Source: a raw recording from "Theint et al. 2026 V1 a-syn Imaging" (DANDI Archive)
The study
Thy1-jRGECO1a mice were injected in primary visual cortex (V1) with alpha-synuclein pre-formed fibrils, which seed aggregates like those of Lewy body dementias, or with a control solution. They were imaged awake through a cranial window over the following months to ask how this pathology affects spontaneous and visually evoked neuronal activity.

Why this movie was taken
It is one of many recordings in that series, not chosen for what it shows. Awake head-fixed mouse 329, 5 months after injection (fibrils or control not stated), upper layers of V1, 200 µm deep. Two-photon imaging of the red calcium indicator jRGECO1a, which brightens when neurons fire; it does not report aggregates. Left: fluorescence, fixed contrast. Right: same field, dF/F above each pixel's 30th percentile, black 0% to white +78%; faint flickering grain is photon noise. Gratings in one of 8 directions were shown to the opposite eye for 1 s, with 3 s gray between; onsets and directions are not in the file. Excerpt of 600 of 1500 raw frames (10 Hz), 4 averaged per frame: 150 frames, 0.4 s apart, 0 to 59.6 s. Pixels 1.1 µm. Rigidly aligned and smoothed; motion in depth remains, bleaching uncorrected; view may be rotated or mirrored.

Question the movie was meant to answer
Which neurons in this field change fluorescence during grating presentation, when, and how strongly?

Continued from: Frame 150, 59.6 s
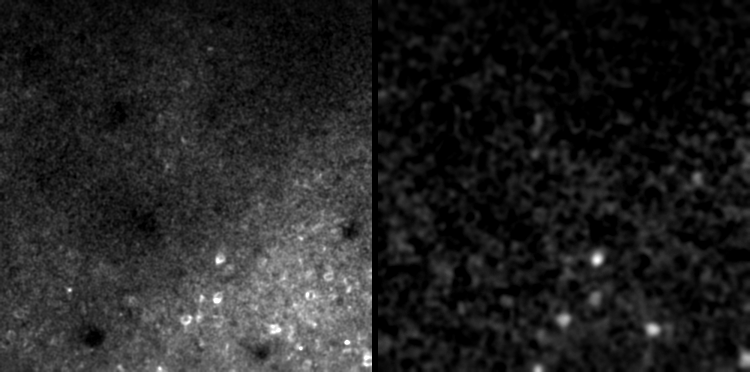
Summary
Layer 2/3 pyramidal neurons of V1 integrate input from layer 4 and from one another, while inhibition keeps firing sparse. Spikes admit calcium, jRGECO1a brightens, and clearance returns it to baseline, here usually within 0.4 to 0.8 s, as expected for Thy1-jRGECO1a mice, whose signal halves in about 0.11 to 0.18 s [PMC6181368]. No more than about eight somata were clearly raised at once, and near-silent spells recurred, as at 5.2, 18.0, 20.8–21.2 and 53.2–54.0 s. About fifty sites fired strongly at least once, in changing groups; the largest were at 16.0, 19.6, 31.2–32.0, 47.6–48.0 and 59.6 s. One soma at the margin of the bright region fired in every 4 s cycle, sixteen times from 0.0 to 59.6 s, peaking at about 40 to 110% dF/F over its surroundings. The ringed soma below it joined in about fourteen cycles. Compact bright structures stayed constant while cells and diffuse signal came and went, so large movement in depth is unlikely, although small shifts remain possible. Treatment is unknown, so nothing here bears on alpha-synuclein.

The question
Partly. Onsets are missing from the file, but activity in this field follows a 4.0 s cycle. The margin soma and its partner are the clearest responders, peaking together near each multiple of 4 s. Among all other cells, about 70% of firing onsets fall in the half of the cycle leading up to and including those peaks, and the diffuse signal peaks about 0.8 s before the margin soma. The same 4 s grouping of firing appears in another mouse viewing gratings, but not in two spontaneous recordings, one from this mouse a month earlier. Grating drive, direct or through arousal or movement locked to it, is therefore likely. Which part of the cycle is the grating, and so whether the margin soma answers onset, motion or offset, cannot be read, nor can direction preference. Events such as those at 17.2 and 57.2 s fall outside the active half and were probably spontaneous. Strong cells reached the +78% display limit (16.0, 19.6, 31.6, 47.6 s), which hides their true displayed peaks. The 47.2–48.4 s burst and the graded 51.2–52.0 s decay are the cleanest calcium events.

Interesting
1. A cell that fires in sixteen successive cycles cannot be sharply direction-selective if directions varied, so it is broadly tuned or answers something common to all gratings, such as contrast onset or offset, or arousal. By contrast, one soma deeper in the bright region fired near 0, 8, 16, 32, 48 and 60 s only, as a tuned cell might. High confidence in the rhythm, low in its cause. Test against the stimulus log, with pupil and running records.

2. Several compact bright spots persist in raw fluorescence and do not change when the diffuse signal does. jRGECO1a accumulates in lysosomes, including in Thy1 lines [PMC4846379, PMC6181368], so these may be indicator deposits; lipofuscin or filled somata would also fit. Moderate confidence that they are largely activity-independent, except one that coincides with the 47.6 s cell. Test with lysosomal staining and unlabelled controls.

3. The diffuse signal rises and falls by about a tenth across the field, partly on the 4 s cycle and ahead of the margin soma. Activity of axons and dendrites is the likeliest source: in mouse V1, neuropil answers gratings more reliably than nearby somata [PMC5519560]. Elevations that outlast a grating (13.6–15.2 s) may add arousal. Moderate confidence; test with the stimulus log and a calcium-insensitive reference fluorophore.

